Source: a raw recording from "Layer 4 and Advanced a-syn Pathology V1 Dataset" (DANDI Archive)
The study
Alpha-synuclein preformed fibrils, which seed Lewy-like aggregates, were injected into mouse primary visual cortex (V1), and neuronal calcium was later imaged there in vivo, to follow activity in layer 4 and at an advanced stage of pathology.

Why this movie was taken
It is one of many recordings, not picked for its content, and belongs to the advanced-stage set. It is a spontaneous activity run in live Thy1-jRGECO1a mouse 1229, 13 months after injection; the file does not say whether fibrils or control were injected. Two-photon imaging shows jRGECO1a, a red calcium indicator in excitatory neurons that brightens when they fire; it does not label aggregates. Left: fluorescence, fixed contrast. Right: same field, rise above each pixel's 30th percentile in this clip, black 0% to white +106%; fine speckle is noise and embossed edges are tissue motion. The clip runs 0 to 59.6 s in 150 frames, each averaging 4 raw frames taken at 10 Hz (raw frames 2193-2792 of 3000), then rigidly aligned and smoothed in time and space, so brief events are blurred. Bleaching is uncorrected; spatial scale is not recorded; the view may be rotated or mirrored.

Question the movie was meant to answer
What spontaneous calcium activity, if any, do neurons in this field show, where and when?

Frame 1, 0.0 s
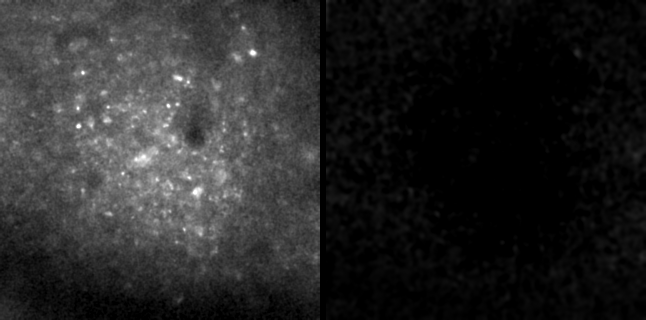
This is a patch of living mouse visual cortex, where excitatory neurons carry the calcium indicator jRGECO1a among unlabelled interneurons, glia and blood vessels. When such a neuron spikes, voltage-gated channels admit calcium and the indicator binds it and brightens within tens of milliseconds. It then dims as pumps clear the calcium; in Thy1-jRGECO1a mice the signal halves in about 0.1 to 0.2 s after the last visual response peak (PMC6181368). With no stimulus, recurrent cortical and thalamic input normally drives sparse firing, sometimes in shared bouts that follow arousal. In other work, alpha-synuclein fibrils seed aggregates that impair synapses and can shift neuronal excitability. The run asks what activity remains 13 months on, although this animal may be a control.

No neuron stands out as active at the start. The almost black rise map is weak evidence of rest, because its baseline comes from the whole clip and hides anything dimmer than that. Resting fluorescence shows a diffuse neuropil of dendrites and axons, a few larger bright bodies that may be somata, and many small, intense puncta. Those puncta need not be active; jRGECO1a accumulates in LAMP-1-positive lysosomes (PMC4846379), and an aged brain also holds autofluorescent lipofuscin, while some could be neurites in cross-section. They cannot be read as aggregates. The dark gap near the centre is probably a blood vessel, which excludes the indicator.

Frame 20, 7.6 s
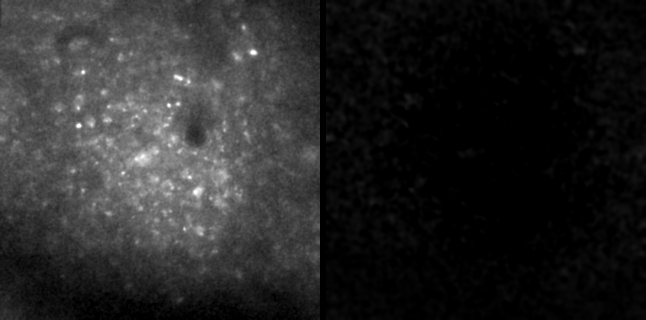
The first excitatory neuron switches on near the end of this interval, in a field that is otherwise quiet. A soma well below and to the right of the vessel, barely distinct from the neuropil until 6.0 s, brightens by about 30% between 6.0 and 7.2 s, and a short process running from it toward the vessel brightens with it. A soma and its neurite rising together at this speed fit calcium entering during a run of spikes. The rise map misses this, because its baseline is set by the higher levels of the whole clip; the fluorescence itself shows it.

Two weaker rises, of roughly 10 to 20%, occur in diffuse patches just above and right of the vessel and well below it. Slight tissue movement could contribute to these. The broad neuropil does not rise, so there is no shared population bout.

The intense puncta keep nearly the same brightness, which fits indicator held in lysosomes, or lipofuscin, better than repeated firing. Isolated spikes elsewhere could still be missed through averaging, and one active cell says nothing about pathology.

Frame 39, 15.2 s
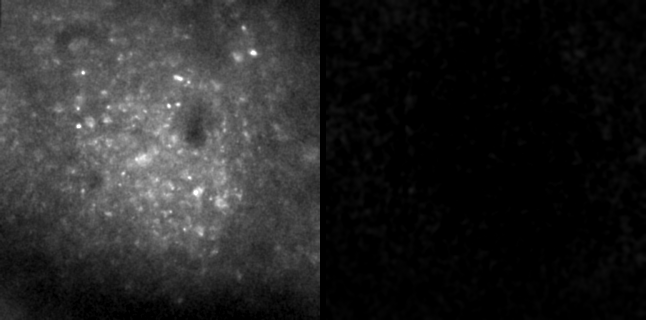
More excitatory neurons switch on, each at its own moment, and they stay bright. The first cell, below and right of the vessel, climbs from about +30% to +60% above its starting level. A thin neurite, probably its dendrite, lights up from it toward the tissue left of the vessel, clearest from about 11 s. Two compact bodies appear between about 10 and 13 s, one between the vessel and the lower-left tissue (about +45%) and one left of the vessel (about +25 to 30%). The patch just above and right of the vessel steps up near 14 s. None of these falls back before 15.2 s.

Separate onsets at separate sites, with a soma and a long process brightening together, point to calcium entering individual neurons. They stay almost invisible in the rise map, whose baseline already includes their later brightness. A small depth change may add to them, since a little structure beside the first cell dims by about 10%, but most puncta hold steady and the alignment barely shifts.

The neuropil has hardly risen, so this is recruitment cell by cell and not a shared bout. Held levels would need continued firing or slow calcium clearance.

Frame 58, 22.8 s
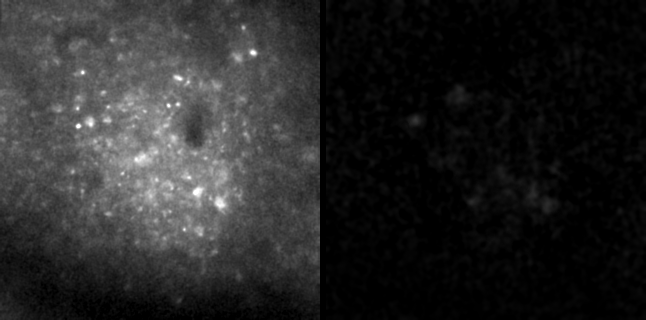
Recruitment continues, and the surrounding neuropil now begins to rise with it. The first cell, below and right of the vessel, has roughly doubled its starting fluorescence by about 21 s and keeps climbing. Its neighbourhood brightens too, and the rise map starts to show it from 19 to 20 s. The compact body far to the vessel's left, slightly raised since about 9 s, steps up near 20 s to about +40%. A third patch, between that body and the vessel, starts near 21 to 22 s and is weak, around 10%.

The bodies that switched on before 15 s have not fallen back. A single spike's transient would be over within a second, so each would need continuous firing, or calcium that its pumps are slow to remove. The neuropil rise, still only a few per cent, could be the dendrites and axons of these and neighbouring cells filling with calcium.

A slow depth shift could contribute to weak rises, but the intense puncta beside the left body stay steady while it steps up, which favours calcium.

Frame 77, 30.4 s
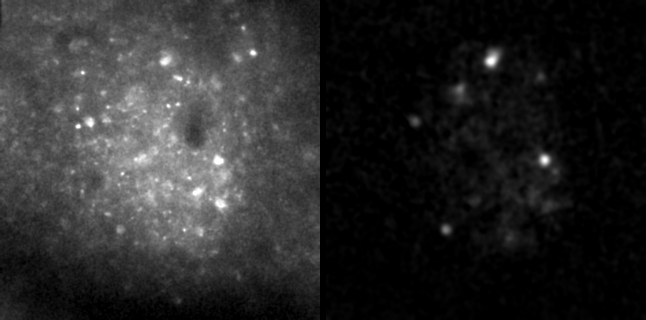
Individual excitatory neurons are now firing strongly, one after another, over a weak neuropil rise. Upper left of the vessel, a body begins to brighten by 25.2 s at its upper end; a second lobe just below joins by 28.0 s and dominates by 29.2 s. These could be two touching cells recruited in turn, or one soma and its proximal dendrite. Another cell appears faintly at lower left by 29.2 s and strengthens. A compact body just below and right of the vessel jumps from undetectable to near the top of the scale between 29.2 and 30.4 s, probably a spike burst.

These strong, local rises while neighbouring puncta stay steady make calcium far likelier than the depth shift considered earlier. The staggered onsets suggest loosely coordinated recruitment rather than one synchronous volley. The left body and the patch between it and the vessel stay raised, consistent with continued firing. The strongest cells have not yet decayed, and nothing here distinguishes pathology from normal activity.

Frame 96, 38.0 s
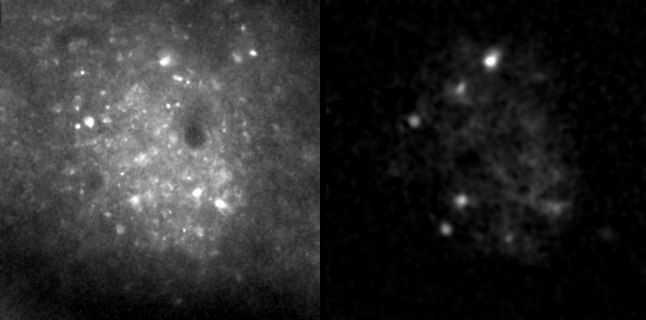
One neuron clears its calcium while its neighbours stay loaded and new cells join. The compact cell below and right of the vessel, brightest at about 30.4 to 31 s, loses half its rise by about 34 s and reaches the level of the neuropil around it only by about 37 to 38 s. This is a rise and fall of the kind a calcium transient should show. It is far slower than the indicator's own decay, so its firing probably tapered off over seconds, or clearance was slow.

Meanwhile the left body climbs further in two steps between about 32 and 35 s. The lateral edge of the first cell, further below the vessel, brightens from about 33 to 35 s; this could be one of its processes or an adjoining cell. A new cell beside the lower-left one switches on between 36.4 and 38.0 s. The neuropil rise spreads through much of the central field, fitting more synaptic, dendritic and axonal calcium, but it is gradual and has no sharp shared onset.

The upper-left and lower-left cells stay near the levels they reached. Sustained firing or slow calcium clearance is likely. None of this identifies pathology.

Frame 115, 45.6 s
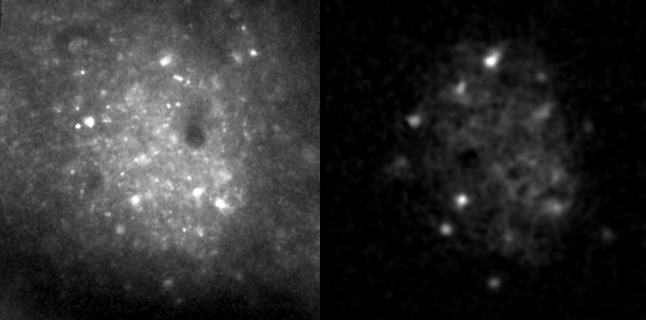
The recruited neurons keep their calcium signal, and more sites join them. The patch to the right of the vessel jumps by about 35 to 40% between 42.4 and 43.2 s, after which it holds. An isolated body well below the lower-left pair starts near 39.6 s and takes over five seconds to reach about +80%. The upper of the lower-left pair climbs a little more, while the upper-left cell and the left body stay near their earlier levels. The central neuropil keeps rising gradually, whereas the outer field does not rise.

jRGECO1a normally dims within a second or so of firing stopping, so plateaus beyond 15 s in several cells would need continuous firing or a failure to clear calcium. A change in imaging depth explains this poorly: onsets are abrupt and occur at different times in different cells, the puncta keep their size and nearly their brightness, and the pale body at far upper left is unchanged. Puncta look softer mainly because the neuropil around them has brightened. The fall of the cell near the vessel after 31 s shows that at least one neuron here could still clear its signal.

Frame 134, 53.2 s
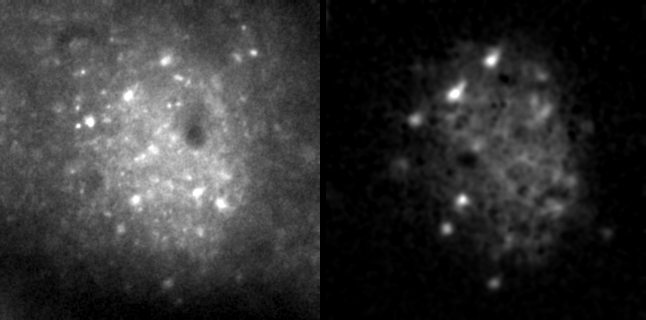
Another excitatory neuron loads abruptly with calcium. The patch between the left body and the vessel, weakly raised since about 22 s, brightens between 46.4 and 47.6 s into a compact body with a tapering extension. This could be a soma and proximal dendrite, or two overlapping structures. Its neighbours barely change at that moment, so slow drift does not explain the jump. The cell then stays at the top of the display for over five seconds, which requires continued firing or slow calcium clearance; a modest decline could be hidden there.

A second, weaker body rises between about 49 and 53 s, left of and below the vessel. It touches a large, bright resting body whose fluorescence stays constant, so that body appears as a dark hole in the rise map. A further site, right of and below the vessel near the edge of the raised area, steps up from 52.4 s.

The neuropil rises further. The puncta left of the vessel now appear as dark dots in the rise map because they stay near their resting brightness while the neuropil around them climbs. That contrast fits stored indicator or lipofuscin beside calcium-loaded neurites, with no need for the tissue to move.

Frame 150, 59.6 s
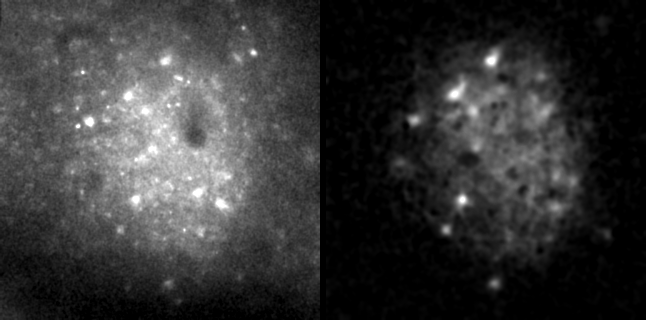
One more excitatory neuron is recruited and, like most before it, does not recover within the clip. It lies just below the cell with the tapering extension, on its vessel-facing side, jumps between 55.2 and 56.0 s, and then holds at about +80% of its starting level to the end, with only small fluctuations. The fast local onset fits calcium entering during a spike burst; the absence of a clear fall over the next 3.6 s fits continued firing or slow clearance. The neighbouring bodies show no matching jump, so drift is unlikely. A fainter site above and left of the vessel climbs over the same seconds.

The cell with the extension, the upper-left cell and both lower-left cells hold their levels, so the plateaus continue. The central neuropil reaches its highest level, roughly 30 to 45% above its start, without a distinct shared onset, while the outermost field stays flat.

Across the minute, neurons switch on one after another and stay bright, and only the cell beside the vessel has clearly fallen back. That pattern is unusual for ordinary spontaneous firing, but it does not separate pathology from control, and stress from prolonged imaging could produce it too.

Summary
Excitatory cortical neurons fire when recurrent and thalamic input drives them; calcium enters with the spikes, jRGECO1a brightens, and clearance dims it again. Here neurons switched on one after another and most did not dim again. The first, a cell well below and right of the vessel, rose from about 6 s together with its neurite and had doubled by about 21 s. Others joined at about 10 to 14 s, the left body strengthened near 20 s, the upper-left and lower-left cells switched on between 24 and 30 s, a second lower-left cell near 37 s, a patch right of the vessel near 43 s, the cell with the tapering extension near 47 s and its neighbour near 55.5 s. Only the compact cell beside the vessel clearly recovered, rising by 30 s and reaching its surroundings by about 38 s. The central neuropil rose slowly from about 20 s to roughly 30 to 45% above its start, with no synchronous bout. Puncta kept their size and nearly their brightness, so depth drift was small.

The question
The movie answers this partly. It shows staggered calcium rises in roughly thirty scattered sites of the central field, starting about 6 s in, and no shared burst. The rise map hides those before about 18 s, because its baseline comes from the whole clip. The clearest transient is the cell just below and right of the vessel, bright at 30.4 s. Abrupt onsets such as 46.4 to 47.6 s and 55.2 to 56.0 s fit spike bursts, but the plateaus that follow cannot be read as ordinary firing. In a grating run of the same mouse a month earlier, rises fell back and no site was still near its peak at the end. Isolated spikes could be missed throughout. With no treatment label, one minute says nothing about pathology.

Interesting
1. Cells loaded with calcium and stayed loaded, some for 30 s or more. Sustained firing, failing calcium clearance or stress from prolonged laser exposure could each do this; in unlabelled brain, rising fluorescence during multiphoton imaging marks photodamage (PMC4208781). Confidence that the rises are mainly calcium is moderate to high; confidence in a cause is low. Patch recording of a plateaued cell, and repeating the run at lower laser power, would separate these.

2. Recruitment was local and sequential, with the neuropil rise following the first cells by more than ten seconds. This could be spreading excitation through a weakly inhibited network; mice with alpha-synuclein fibrils injected in the striatum had raised spontaneous activity and fewer GAD67 neurons in somatosensory cortex (PMC8643497). Confidence is low, since this mouse's treatment is unknown. Known treatment groups, interneuron imaging and EEG would test it.

3. Many intense puncta stayed nearly constant while bodies and neuropil beside them brightened, suggesting lysosomal indicator (PMC4846379) or lipofuscin. Confidence is moderate to high that most are not firing and low on their identity. Emission spectra, unlabelled aged mice and LAMP1 staining would distinguish these; phospho-synuclein staining of the same field would show whether they relate to aggregates.

